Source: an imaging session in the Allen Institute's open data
# The busiest cell fires between the pictures: upper-layer visual cortex in a running, well-trained mouse

In this patch of primary visual cortex, the most active excitatory neuron is switched off by every picture the mouse has been trained on. It fires on the blank screen between pictures, fires hardest when a picture fails to appear, and does so almost only while the mouse runs. This one cell produced a quarter of all the activity detected in 77 neurons during an hour of visual work.

It is the extreme member of a small group. The cells that seem to announce a missing picture are largely the cells that were already active on an empty screen before the task began. Most of their neighbours stay nearly silent through thousands of familiar pictures, and many come alive for a film. The pictures did little to the total amount of activity here. They mainly set which cells fired, and when.

## The circuit and the experiment

The neurons lie 175 micrometres deep, in layer 2/3 of primary visual cortex. Excitatory cells in this layer combine visual input from layer 4 with feedback and signals about the animal's state, and pass the result to other cortical areas. Local inhibition holds their firing low. One well-studied control runs through two kinds of inhibitory neuron: somatostatin cells inhibit excitatory cells, and VIP cells inhibit the somatostatin cells. Neither kind was recorded here, so every statement below about inhibition is an inference.

A female mouse, 116 days old, ran on a disc with her head fixed while a two-photon microscope imaged the calcium indicator GCaMP6f 31 times a second. A natural picture appeared for a quarter of a second, followed by half a second of gray, over and over. Occasionally it changed to another of eight pictures, and a lick within 0.75 seconds earned water. Licking early postponed the change. She had seen these pictures in 22 earlier sessions. On 166 occasions a scheduled picture was omitted. Five minutes of gray came before and after the task, and ten showings of a 30-second film came last. She ran for nearly nine tenths of the task, averaging 29 cm/s over the hour.

"Activity" below means the summed size of detected calcium events. These mostly reflect bursts: under typical imaging conditions, often fewer than 10% of single spikes are detected (Huang and colleagues, eLife, 2021). A silent cell is therefore one that rarely bursts. Unless a source is named, all numbers come from this one session.

## Four cells supply half the activity, and a film wakes the others

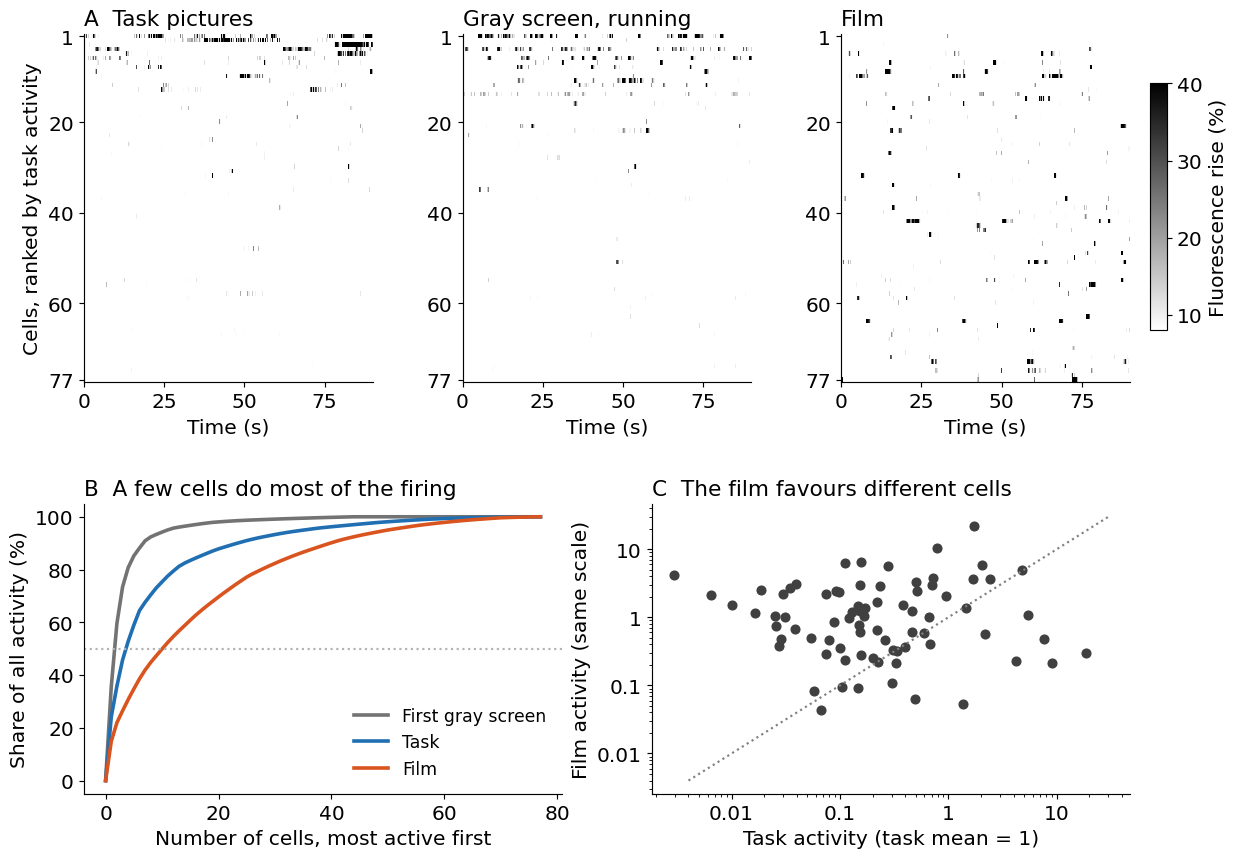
*Figure 1. A: 90-second excerpts, with cells in the same order. B: how activity is shared among cells. C: each cell in task and film; the dotted line marks equality.*

During the task, four cells supplied half of all activity, and 51 of the 77 had less than one event a minute. Thirty cells distinguished among the pictures better than chance, but most did so with rare events. On 61% of repeats, no cell had a detectable event while the picture was up. Averaged over time, activity in the task was only 14% higher than on the gray screen before it, and 8% lower than on the gray screen after it.

The quiet cells were able to respond. The film nearly doubled total activity and spread it more widely, so that eleven cells were needed to make up half. Forty-one cells followed the film reproducibly across showings, including 27 of the 51 that were quiet in the task. The four leaders of the task dropped to between 2% and 20% of their task activity. A cell's rank in the task said nothing about its rank in the film (rank correlation 0.02).

Narrow tuning is the simplest explanation. Eight still pictures probably miss the features that most of these cells need, whereas a film offers hundreds of frames and movement. Training may contribute, since familiar pictures are known to drive layer 2/3 less than new ones (Garrett and colleagues, eLife, 2020). The mouse also sat still for most of the film, which may explain part of the reshuffle. During the rest on gray just before it, the quiet cells had already reached over a third of their film activity, although total activity was ordinary.

## The cells that answer an omission are the cells that lead on gray

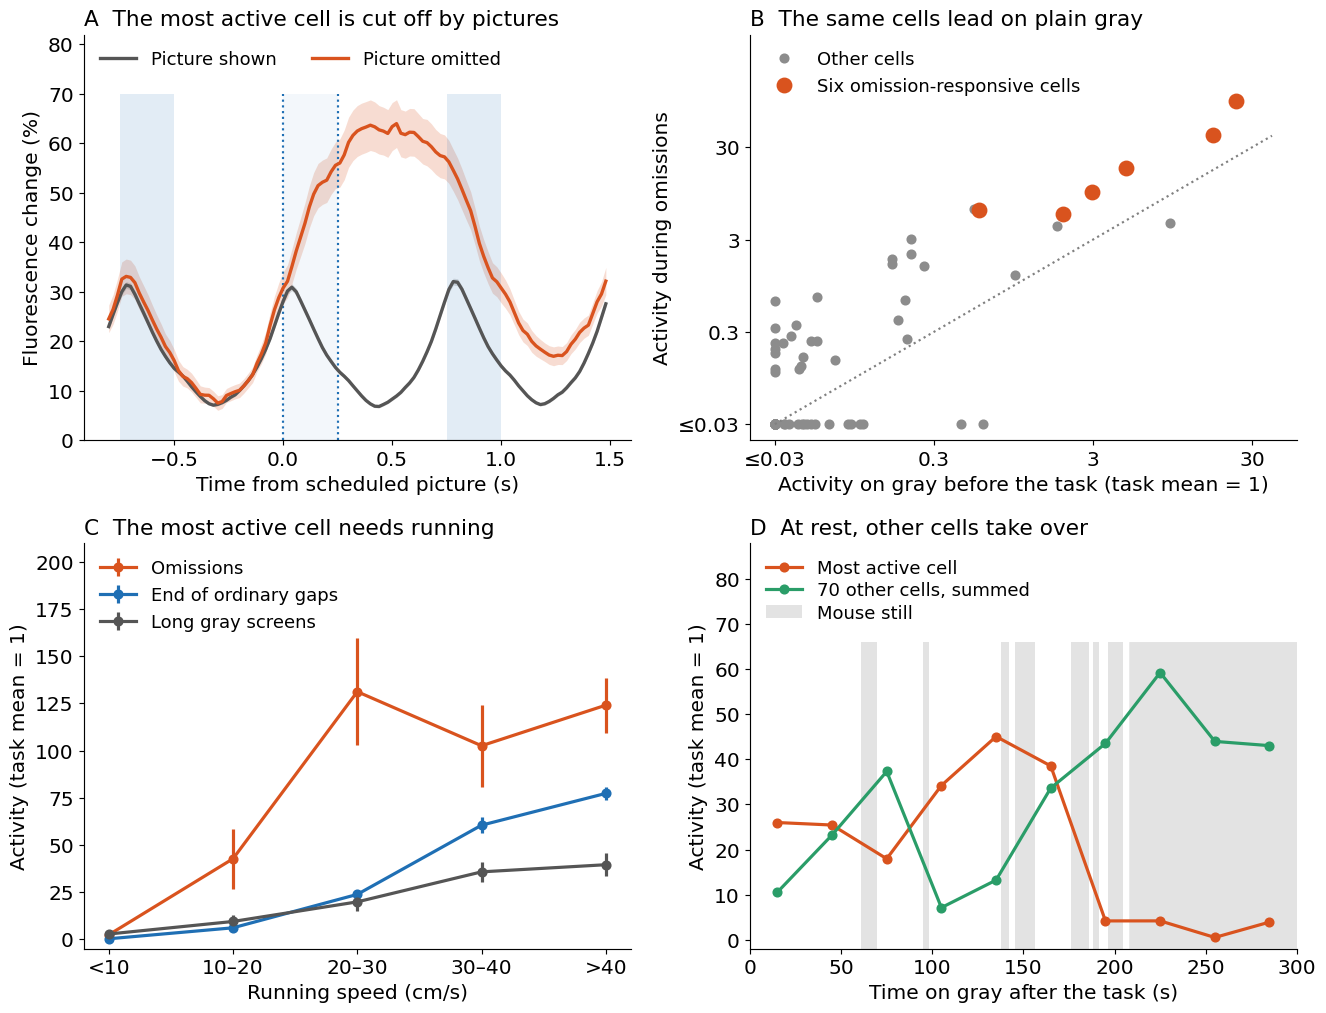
*Figure 2. A: blue bands mark pictures, and dotted lines mark the one shown or omitted. B: each dot is a cell. C and D: dependence on running and rest. Activity is scaled so that the average cell in the task equals 1. Bars and bands are standard errors.*

Six cells, 8% of the population, reliably increased their activity when a picture was omitted. They supplied 85% of all activity during omissions, and the most active cell alone supplied about half. Its signal rose far more than that of the surrounding mesh of axons and dendrites, the neuropil, so it is not borrowed light. Another of the six, like a few others among the 77, looks more like a dendrite than a cell body.

The most active cell's timing shows how the response arises (Figure 2A). It begins to fire late in the gap, before the next picture is due. If the picture comes, it cuts the firing off within 0.1 seconds. If the picture does not come, the rise continues and then levels off. Between 0.1 and 0.35 seconds after a scheduled onset, the cell had an event on 9 of 4,638 real pictures and on 79 of 166 omissions. All eight pictures silenced it. In that window, five of the six cells fell to between 1% and 15% of their activity on plain gray. The sixth was not suppressed on average.

The same six cells stood out before any picture had been shown that day. On the opening gray screen they ranked first, second, fourth, fifth, sixth and tenth of 77, and supplied 75% of the activity (Figure 2B). The third-ranked cell fired in ordinary gaps but no harder in omissions. Among the other 71 cells, activity on gray predicted activity in omissions with a rank correlation of 0.46.

The likely mechanism is release from suppression. These cells have a standing drive on a blank screen, each picture interrupts it, and an omission leaves it uninterrupted. Electrical recordings in this task similarly found that visual cortical firing ramps through an omission without a break (Nitzan and Buzsáki, Science Advances, 2025).

One result goes against the simplest version of this account. During omissions the six cells were 3.6 times as active as on the long opening gray screen, and an excess of three to four times remained at matched running speeds. They overshoot their resting level. A rebound from inhibition could do this, and so could a learned expectation of the next picture. Pictures always came on the same schedule, so the two cannot be separated here.

## Running opens the gate for the strongest of these cells

The most active cell needed locomotion as well as a blank screen (Figure 2C). Below 10 cm/s it fired at the end of 3 of 901 gaps. Above 40 cm/s it fired in 656 of 1,718. It answered 2 of 24 omissions at the slow speeds and 54 of 68 at the fast ones. To this neuron, a missing picture is almost invisible when the mouse stands still.

The same dependence held on the long gray screens and away from licking. Speed predicted 17% of the gap-to-gap variation in the cell's brightness in held-out data. Pupil size, eye position, licking and sideways movement of the brain added almost nothing. Nor was the cell sliding out of focus at each stop, since its baseline brightness differed by only about 7% between slow and fast running.

In the task, where slowing usually meant licking, running was no general amplifier. It was associated with more activity in five cells and less in 17, weakly in most cases. Among the six omission cells, the two strongest preferred fast running and two others preferred slow. During the film, however, 20 seconds of running bouts came with nearly triple the total activity.

The strongest cell behaves much like a VIP neuron. In this task VIP cells are suppressed by familiar pictures, ramp up between them and keep ramping through omissions, a pattern that was not prominent in the excitatory population (Garrett and colleagues, 2020). VIP cells are also closely tied to locomotion and favour low contrast, as do many layer 2/3 excitatory cells (Millman and colleagues, eLife, 2020). A reasonable guess is that a few excitatory cells are unusually sensitive to the relief from inhibition that VIP cells provide. The cell's excitatory identity rests on the genetic label alone, so a stray labelled interneuron cannot be excluded.

## At rest, spontaneous activity changes hands

The mouse ran on and off for about three minutes after the last picture, and the cells that favour gray kept firing. She then settled, and for the final 90 seconds she was still, with a pupil about 30% narrower. The screen did not change, and total activity fell by only 11%. Its distribution changed much more (Figure 2D).

The most active cell lost 91% of its activity. The six omission cells' share fell from 67% to 25%. Meanwhile the 70 cells outside the group that favoured gray became 2.4 times as active, with four supplying most of the gain. Brief earlier pauses, when the pupil was still wide, had also quieted the leading cell and roused the others, so the switch followed stopping more closely than the fall in arousal. The cells active at rest were not clearly the ones the film would favour next (rank correlation 0.16, within chance).

Spontaneous activity in this patch therefore resembles activity during omissions more closely when the mouse runs (rank correlation 0.69) than when she rests (0.46). Running may hold the network in a steady state in which only a few cells reach threshold, while the larger fluctuations of rest let others through. There was only one long rest on gray.

## The blank interval holds a short sequence that depends on the picture

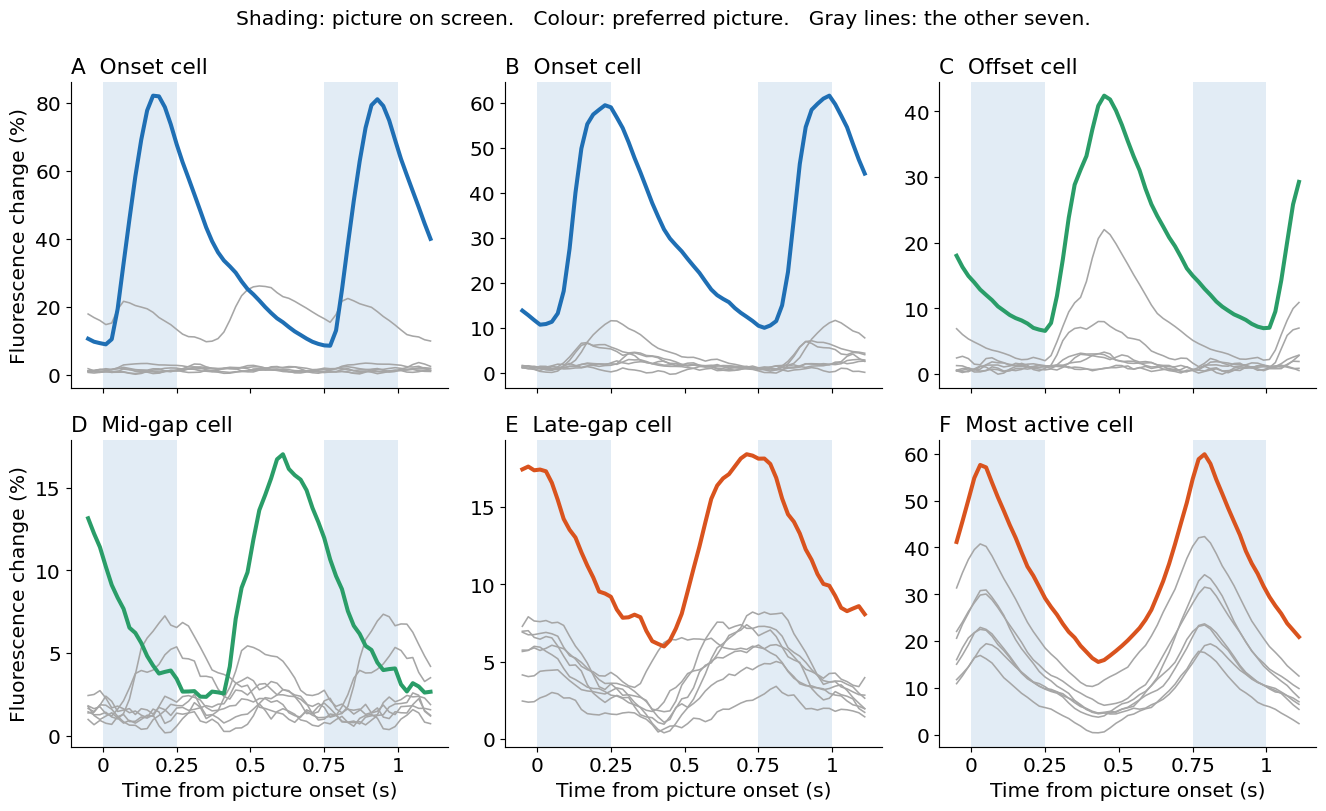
*Figure 3. Average responses of six cells to repeated pictures. Colour marks each cell's preferred picture. Vertical scales differ.*

Strongly responding cells took turns across the 0.75-second cycle. Three onset cells began to brighten 0.04 to 0.08 seconds after their preferred picture appeared. An offset cell began at 0.28 seconds, just after the picture vanished. A mid-gap cell began at 0.42 seconds and peaked at 0.6. Three late cells, including the most active one, began between 0.44 and 0.53 seconds and peaked around the next picture's arrival. These later signals are new rises in calcium, so they cannot be the fading glow of an earlier burst.

The gap responses depended on which picture had just gone. The offset and mid-gap cells were about 12 and 13 times as active after their best picture as after the others. The late cells were broader, at two to three and a half times. Each cell's pattern of preferences was similar in the two halves of the hour (correlations of 0.86 or more).

The gap was consequently almost as informative as the picture itself. Events in a single gap identified the picture on 28% of held-out showings, against 30% for events in the onset response and 12.5% by chance. Without the three onset cells the gap still gave 26%. Running, pupil size and brain motion together gave only 16%.

The offset cell needed a real picture. It fired after 46% of repeats of its preferred picture, but after none of 31 omissions of it. It followed the offset about as promptly as the onset cells followed the onset, which suggests a direct response to the picture's disappearance. The later cells may be emerging at different rates from inhibition whose strength depends on the picture.

The trace of the picture outlasted an ordinary gap. Events during an omission, 0.6 to 1.25 seconds after the last picture vanished, still identified it about 24% of the time. That beats shuffled labels and matches the 25% from an equally small sample of ordinary gaps. The omission response is thus no pure signal of absence, though nothing here shows that the mouse uses the information.

## One showing adapts the response, and an hour adds little

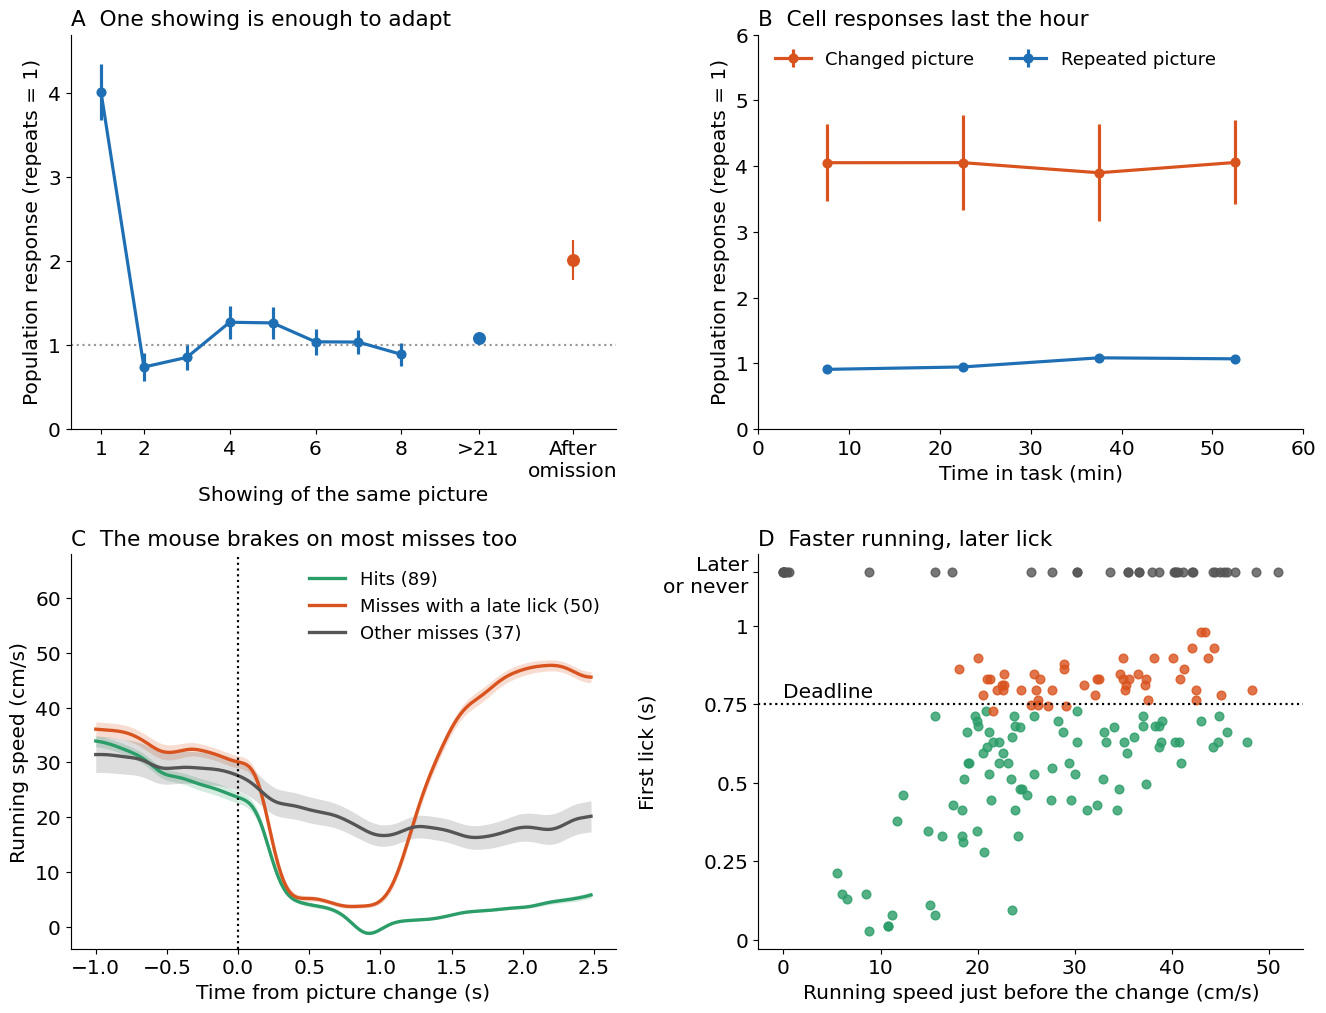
*Figure 4. A and B: activity of all cells in the quarter second after picture onset. C and D: running and licking at picture changes, with the same colours in both panels.*

A changed picture evoked four times the activity of a repeated one. The population's whole drop had occurred by the second showing, and more than twenty repeats brought no further loss (Figure 4A). The advantage held for all eight pictures and survived removal of the three strongest onset cells. It was not caused by braking or licking: repeats at which the mouse braked and licked evoked an ordinary repeat response.

Cells differed in how much they gave up. The three strong onset cells kept 48%, 31% and 12% of their first rise in brightness. The last of these fired on all 21 changes to its preferred picture and on only 12% of repeats, which makes it nearly a change detector for one image. After an omission, which lengthens the blank from 0.5 to 1.25 seconds, the population's response was twice the average repeat, though only 1.4 times the showing just before. One of the three cells recovered fully and supplied most of that gain, one recovered partly and one not at all.

Fast, picture-specific loss with recovery over seconds is what depressing synapses would produce. A model built on such synapses matches cortical responses and mouse errors in this task better than one built on persistent activity (Hu and colleagues, PLoS Computational Biology, 2021). The uneven recovery here hints at more than one time constant.

Across the hour, the change response stayed between 3.9 and 4.2 times the average repeat response in each quarter, even as the pupil widened by 23% (Figure 4B). Repeat responses did not decline either. The neuropil did fade: its response to repeats roughly halved after the first quarter-hour. Some slower adaptation may therefore occur in the inputs, or below the threshold for a burst.

## Most missed changes were answered, but too late

By the task's scoring, the mouse did poorly. She licked too early on 434 of 639 trials, earned water on 89 of 176 changes (51%) and licked on 8 of 24 sham changes (33%). Yet on 50 of the 87 misses she braked hard and licked within one second, typically at 0.83 seconds, just past the deadline (Figure 4C, D).

She had a routine of sprinting, slowing and licking about every 5.5 seconds, and she rarely began licking at speed. Some hits were lucky products of this routine, and ten came within 0.15 seconds of the change. But changes clearly interrupted it. A lick followed within one second on 79% of changes, against 36% of repeats matched for speed and time since the last lick. Faster running went with later licks (Figure 4D). Her hit rate was 76% at 5 to 25 cm/s and 32% above 35 cm/s.

The cortex signalled the change just as well on the late trials. The population response was 5.0 times the repeat level on late licks and 3.9 times on hits, not a reliable difference. On the remaining 37 misses it was 2.5 times. That shortfall was not reliable once picture identity was taken into account, although the neuropil response was clearly weaker. Some of those may have been real failures of seeing. On late trials she braked as promptly as on hits made from a run, typically dropping below 10 cm/s by 0.27 seconds against 0.26. The time was lost between slowing and licking.

## What this patch of cortex does

In this mouse, familiar pictures excite a few sharply tuned cells, most strongly on their first appearance, and suppress a few others that fire on a blank screen. As the suppression lifts, those others fill the gap in a way that depends on the last picture and on the animal's speed. An omission probably exposes that recovery at full strength. A cell that looks like a detector of missing pictures can thus be, in large part, a cell that is active on gray and has been left uninterrupted.

The detailed timing rests on fewer than ten strongly active neurons in one plane, so the proportions may differ elsewhere. Varying the length of the gap while recording inhibitory cells would show whether the late firing counts from the end of the last picture or towards the arrival of the next.

